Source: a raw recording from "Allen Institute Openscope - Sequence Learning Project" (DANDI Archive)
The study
Head-fixed mice on a running wheel passively watch three 2 s greyscale natural movie clips (A, B, C) while two-photon microscopy images four visual cortical areas at two depths each. Random-order sessions come before and after training sessions with the fixed sequence A-B-C. The study asks whether cortical neurons come to predict a learned sequence, and whether this is common to several areas.

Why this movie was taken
It is one recording of many, not chosen for what it shows, and may be uneventful. Training session, repeats 395-405 of 500, 39 min in, one earlier training session on record. Awake male mouse 683238, 101 days old, Cux2-CreERT2;Camk2a-tTA;Ai93 (GCaMP6f in upper-layer excitatory neurons, brighter when a cell fires). Primary visual cortex, 271 µm deep. Left: fluorescence. Right: dF/F against each pixel's median in this clip, black 0% to white +40%; flickering speckle is noise. 142 frames, 0-59.32 s, about 0.42 s apart, each averaging 4 raw frames, so fast events are blurred; smoothed, motion-corrected, 1.2 µm pixels. A starts at 2.8, 8.8, 14.8, 20.8, 26.9, 32.9, 38.9, 44.9, 50.9 and 56.9 s; B follows 2 s and C 4 s after each A (clip opens during B; C at 0.8 s). Running speed 0 throughout.

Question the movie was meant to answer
Which cells, if any, change in fluorescence, when, and is there any relation to the clip sequence?

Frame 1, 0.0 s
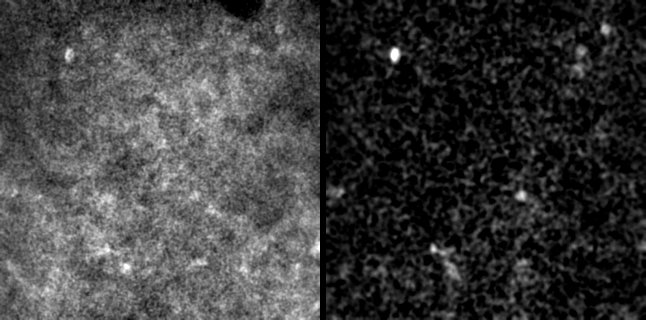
This is layer 2/3 to upper layer 4 of primary visual cortex in an awake, stationary mouse, where excitatory neurons receive thalamic and local input plus feedback from higher areas. When a GCaMP6f-expressing neuron spikes, calcium enters through voltage-gated channels and the sensor brightens, then dims over several hundred milliseconds as calcium is cleared. Such neurons typically fire sparsely, each preferring particular image features. The repeated A-B-C order tests whether activity merely follows each clip or comes to reflect what should come next, which would require learned changes in local or feedback synapses.

Clip B is now on screen, and only a few neurons appear active. One compact source near the upper left is strongly above its clip median and also stands out in raw fluorescence; a weaker one lies right of centre, with fainter spots toward the upper right. An elongated patch in the lower part of the field is probably a neurite or adjoining active structures. Most of the tissue is diffuse neuropil with few distinct somata, and the dark notch at the upper edge is probably a blood vessel, which lacks sensor. These signals could be responses to B, leftovers from A or spontaneous firing; one frame cannot separate them.

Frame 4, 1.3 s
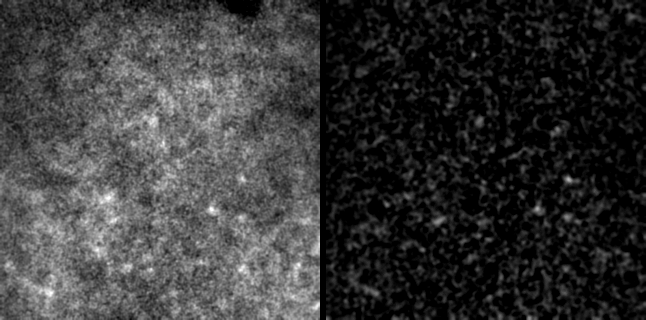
Four excitatory neurons spread across the centre and right of the field fire almost together, probably in short bursts. Their compact, soma-sized GCaMP6f signals peak at 0.8 s, 25-50% above baseline. By 1.3 s one has collapsed to about a fifth of its peak while the other three keep more than half, so clearance is under way but some cells probably fired longer. The peak coincides with the change from B to C, so shared drive from the images around the change is plausible. However, the lowest of the four was already brightening at 0.4 s, during B, so late-B activity, anticipation of C or spontaneous co-firing remain possible. One transition, sampled every 0.42 s, cannot separate these; the same cells would have to recur at later B-to-C changes. A brief axial movement could also make several cells appear at once.

At the same moment the diffuse neuropil signal drops across the field, then recovers by 1.3 s, so these few cells burst while the surrounding network is, if anything, less active. Meanwhile the upper-left source active during B dims steadily and is gone by 1.3 s, consistent with decay from earlier spiking.

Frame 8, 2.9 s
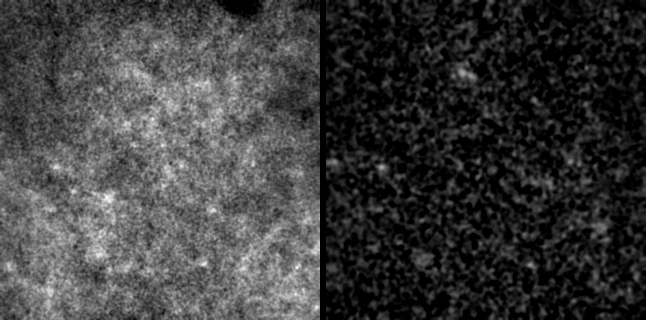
Different excitatory neurons fire in turn as clip C plays, so activity passes through a sparse, changing set rather than one group staying on. At 1.7 s, about 0.9 s into C, one upper-left source flashes strongly while about five weaker ones brighten down the right side; by 2.1 s the first is only a faint residue. A different cell at the left then brightens and stays bright through 2.5 s, probably from sustained or repeated spiking, before fading by 2.9 s. Lower-left cells are briefly active alongside it, and another cell toward the upper right peaks at 2.5 s.

This staggering would fit neurons tuned to different moments of C, but spontaneous firing could look the same until the pattern recurs. The separate time courses make one shared axial shift a poor explanation for all of them.

A has just begun, with no clear population response yet. The faint, broad patch at upper centre comes too close to A's onset to be assigned to it.

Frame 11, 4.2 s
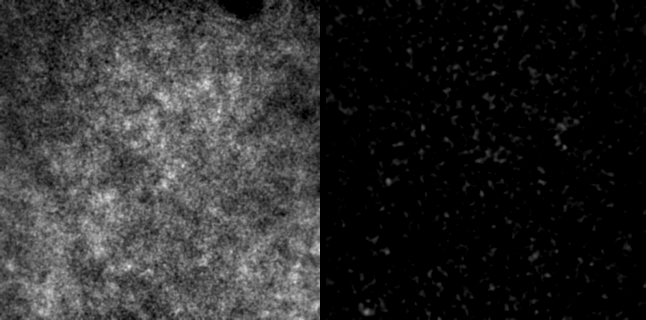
The imaged population becomes quiet during clip A: no neuron fires strongly, and most activity left from late C decays as calcium is cleared. The upper-centre patch is gone by 3.4 s, so it was probably the tail of late-C firing rather than a sustained response to A. A left-side source lingers faintly to about 3.8 s, as expected of slow decay.

The diffuse GCaMP6f signal also drops across nearly the whole field between 2.9 and 3.4 s and stays low. The neuropil mixes many dendrites and axons, so weaker shared input while A plays could explain this. The signal is still high just after A begins and falls only about half a second in, a lag that neural response and calcium clearance would produce, and tissue detail stays as sharp as before, which makes an axial shift unlikely. Stray light from a darker stretch of the clip is harder to exclude.

Only weak, isolated signals remain: a lower-right source already present at 2.9 s lasts to 3.4 s, another near the right edge appears at 3.8 s, and one at the lower left at 4.2 s. Each is barely above noise. Low activity in one A presentation does not show that A drives few cells; later A clips must repeat it.

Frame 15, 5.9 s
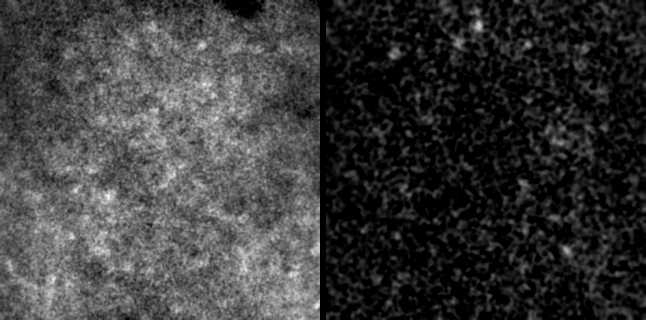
The neurons begin firing again, sparsely, around the change from A to B at 4.8 s. One source at the extreme lower-right corner brightens sharply at 4.6 s in both raw fluorescence and dF/F, then fades over the next two frames, as after a brief burst in late A. A weaker source just right of centre is detectable only at 5.0 s. By 5.9 s, about 1.1 s into B, a few cells near the upper edge and one at the lower right brighten, with a broader, faint rise at the right that is probably neuropil.

The diffuse GCaMP6f signal partly recovers from 4.6 to 5.0 s and stays up, so the low level was largely confined to A. Stronger shared input during B could explain this, but so could screen light.

The opening frame fell at nearly the same point in B. The upper-left site that was then about 50% above baseline now rises only about 14%, barely above noise, so if the same cell responds to this moment of B it does so far more weakly. Large trial-to-trial differences of this kind are common in this cortex.

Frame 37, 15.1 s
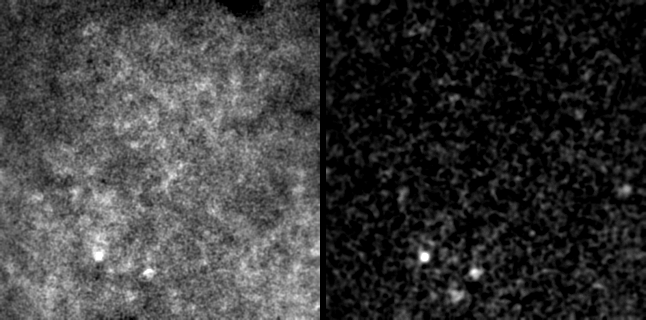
The neurons fire in shifting combinations, with groups of cells bunching late in B and around the C-to-A change. At 6.3-6.7 s, late in B, about half a dozen scattered cells brighten together, and by 6.7 s they include the central member of the opening four-cell group; the other three do not join clearly, so the group itself does not return. At 8.8 s five more brighten at the C-to-A change. One of these, right of centre, is already rising at 8.4 s and still strong at 9.3 s, so it began firing in late C; it is active again, more weakly, at 11.8-12.2 s in B.

In the next B another set is active. A lower-edge cell climbs from 11.8 s to a peak at 12.6 s, just before C, then fades. A left-side cell brightens at 11.4 s and lasts through about 13.9 s, so it probably spiked repeatedly across the change into C. A lower-left cell is faint at 13.5 s and strong at 15.1 s, only 0.3 s into A, which fits late-C firing or a quick response to A's onset.

Diffuse neuropil signal stays up as A begins, falls through A to its lowest at 10.9 s, just into B, and recovers by 11.8 s. This second dip fits clip-linked shared input, though screen light remains possible.

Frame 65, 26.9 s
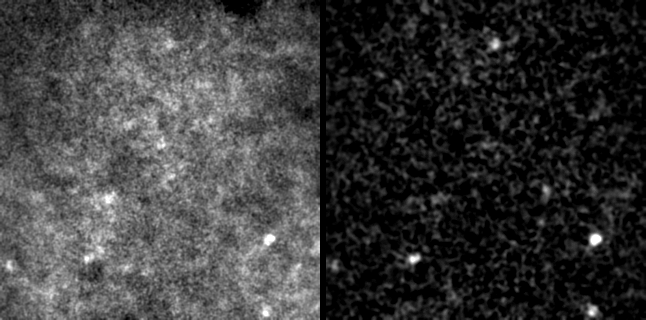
Particular neurons now recur at the same point of the sequence. The lower-edge cell that fired in the previous B fires again from 17.7 to 18.9 s, through B and up to the change. At 18.9 s, as C begins, the rightmost member of the opening four-cell group returns at full strength, and it does so once more at 24.8 s, the next B-to-C change, with renewed spiking at 26.5 s. Its three partners do not clearly join either time, so one cell, not the group, prefers this moment, in two of the last three B-to-C changes. Drive from the end of B, from C's onset, or anticipation would all look alike here.

A lower-right cell behaves similarly at the other boundary. It is silent at 20.2 and 26.1 s, bright at 20.6 and 26.5 s, and peaks at 21.0 and 26.9 s. Both rises therefore precede A's onset, so late-C drive or anticipation is a better explanation than a response to A. It was not bright at 15.1 s.

The diffuse signal drops sharply about 0.8 s into A, at 15.6 s, and stays low until 16.8 s; the next A brings only a shallow fall. At 23.1 s, just into B, an upper-left neurite and its fine branches light up together, probably dendrites filled with calcium by spikes, though an axon is possible. Fading and reappearing spots there until 25.2 s suggest some renewed activity.

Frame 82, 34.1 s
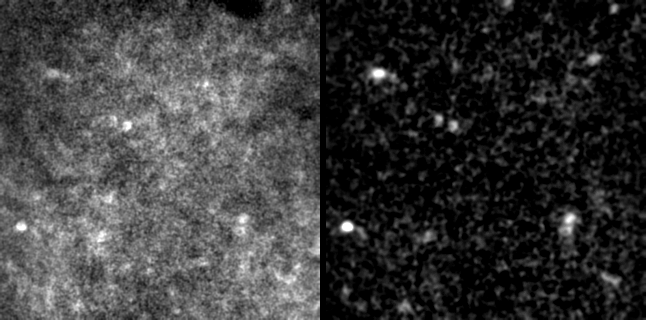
The population moves from near silence in A to its broadest firing so far, which begins in late B rather than in C. By 28.2 s, late in A, only a lower-left cell still stands out; the lower-right cell has faded. Diffuse GCaMP6f signal falls only modestly in this A and rises steeply from 29.9 s. About nine neurons are strongly active at 30.3 s and about fourteen at 30.7 s, just before C starts at 30.9 s. They include the lower-edge cell seen in two earlier Bs and two of the opening four, the central cell and the rightmost one. The rightmost cell is already at full strength at 30.7 s, so in this repeat it was driven in late B and did not need C's first images. Content late in B is the simplest shared drive, though a spontaneous burst or anticipation remain possible.

Firing continues through C with changing members. At 31.6 s a lower-left cell flashes together with its process, probably a dendrite filled with calcium by the same spikes. A second lower-left neuron, nearer the centre, is up by 30.3 s, holds a plateau until 33.2 s and then decays, so it probably spiked repeatedly for about 3 s.

The lower-right cell brightens at 32.8-33.2 s, its third C-to-A change in a row. At 34.1 s, 1.2 s into A, left-edge, upper-left and lower-right sources are active, so mid-A is not reliably silent.

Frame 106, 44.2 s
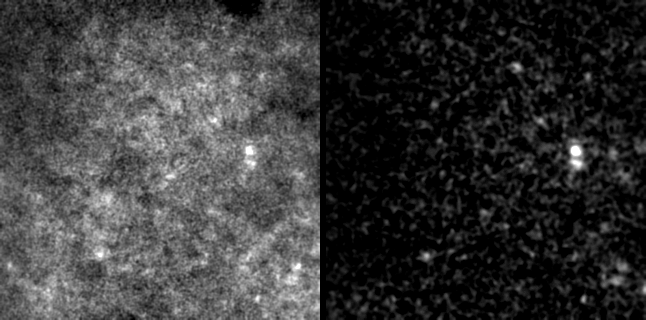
The population winds down from its broad burst, goes quiet in the next A and resumes sparse firing through B and C, with some neurons returning to their place in the sequence. The B that starts at 34.9 s brings no population burst. At 37.0 s, just after C begins, the rightmost cell of the opening group fires again, at about half its earlier strength. A left-of-centre neuron peaks at 37.4 s, 0.5 s into C, and the same site brightens at 43.3 s, 0.4 s into the next C; it also did so at 19.4 s. That repeated delay suggests a feature early in C drives it. An upper-right cell is bright at 37.9-38.3 s and gone by 39.1 s, as expected when calcium clears after a short burst, and it does not return in this C.

Diffuse GCaMP6f signal has dropped by 39.5 s, 0.6 s into A, stays low at 41.2 s, just into B, and recovers by 42.1 s. One lower-right neuron still bursts at 40.0 s, so A is quiet but not empty.

The lower-edge cell is active again at 42.5-42.9 s, late in B, its fourth B, with a lower-right companion at 42.5 s. At 43.8 s, 0.9 s into C, a lower-left cell flashes, and at 44.2 s two adjoining sources right of centre, perhaps neighbouring cells or a soma with its dendrite. C thus recruits a few recurrent cells among many that change from repeat to repeat.

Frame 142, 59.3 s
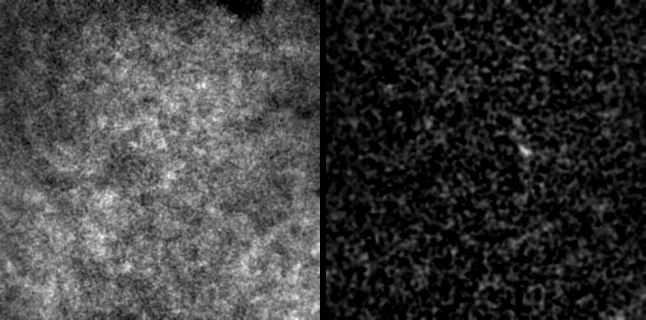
The neurons produce one more broad burst late in B before the recording ends in sparse firing. At 48.4 s, 1.5 s into B, about nine cells across the field fire strongly while the diffuse signal reaches its highest level of the recording. Several had fired late in earlier Bs, among them cells at the centre and near the upper edge. By 48.8 s, at the change to C, the burst has largely subsided, but the rightmost member of the opening group is at full strength, its sixth B-to-C change of ten, and the lower-edge cell is active again. The left-of-centre cell follows weakly at 49.2 s, 0.3 s into C.

Later repeats are quieter, and the last full B brings no burst. A right-side cell fires at 54.7 s just before C, a lower-edge neuron fires strongly at 55.5 s and others at 56.0 s. A lower-left neuron, not one of those seen around A's onset earlier, is bright 0.3 s into A at 57.2 s and weaker at 58.1 s.

Diffuse signal falls sharply in the A that starts at 44.9 s, is low from 50.1 s, before the next A, until 51.7 s, and falls again by 58.5 s, recovering by 59.3 s, 0.4 s into B. It also falls briefly near the B-to-C changes at 48.8 and 54.7 s, as at earlier ones, so that dip is part of the pattern.

Overall, a minority of cells keep a place in the sequence, without firing every time. That is a relation to the clips; whether any of it is prediction needs trial averages and random-order sessions.

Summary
In primary visual cortex, upper-layer excitatory neurons combine thalamic, local and feedback input. GCaMP6f brightens when spikes admit calcium and dims as it is cleared; in this mouse line most isolated single spikes escape detection even in high-resolution images [PMC8060029], so a dark cell is not necessarily silent. In this stationary mouse, most active neurons produced brief, scattered signals against diffuse neuropil. Four cells peaked together at 0.8 s and different cells fired in turn through the first C. The two broadest events began in B: about fourteen neurons at 30.7 s, continuing through C, and about nine at 48.4 s. Diffuse signal typically stayed up at A's onset, fell about half a second later, stayed low into early B, rose late in B and fell briefly at the B-to-C change. By 59.3 s only a weak central source stood out.

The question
Largely answered for timing. Of 134 sites that fired, 25 kept a phase of the six-second cycle at p<0.01, against none for four sham cycle lengths. One cell of the opening group fired at six of ten B-to-C changes (0.8, 18.9, 24.8, 30.7, 37.0 and 48.8 s) and, at 30.7 s, clearly before C. A lower-edge cell fired in five Bs, a left-of-centre cell 0.3-0.6 s into C in four repeats (19.4, 37.4, 43.3 and 49.2 s), and a lower-right cell rose in late C at three successive changes (20.6, 26.5 and 32.8 s). None fired every time, and the four-cell group never returned whole. Prediction is not shown, and the simplest reading is clip content: in a random-order recording of this mouse two days later, A was followed by the same diffuse dip whatever preceded it, and the late-B rise appeared whether grey, A, B or C came next. The left-of-centre site fired there only early in C, whatever came before, although cell matching across days is approximate.

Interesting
1. One lower-left neuron stayed active for about 3 s (30.3-33.2 s), across late B and C. Sustained spiking is likely, since a single burst should decay sooner; a brief internal state or an unusually excitable cell are guesses. The process seen at 31.6 s belongs to a different lower-left cell. Faster imaging, pupil tracking and targeted electrical recording could test this.

2. The neuropil dimmed during A, on average 2%, strongly in about six of ten repeats. Weaker shared drive from A's images is likely. The dip scaled with tissue brightness, spared image sharpness and was not evident in lateromedial cortex of two other mice, which argues against added screen light and axial motion. Blank screens lowered the signal by a similar amount in this mouse. In V1, neuropil responses to gratings are more reliable than those of single cells [PMC5519560], which may be why the dip is clearer than most cells. A sensor-free control would settle it.

3. The branching neurite at 23.1 s lit up without a clearly identified soma. A compact source within its territory at 34.1-36.2 s may be that soma or a thick dendrite. It may be a dendrite invaded by back-propagating spikes, a local dendritic event or an axon. Confidence is low; volumetric imaging of sparsely labelled cells could compare soma and branches.

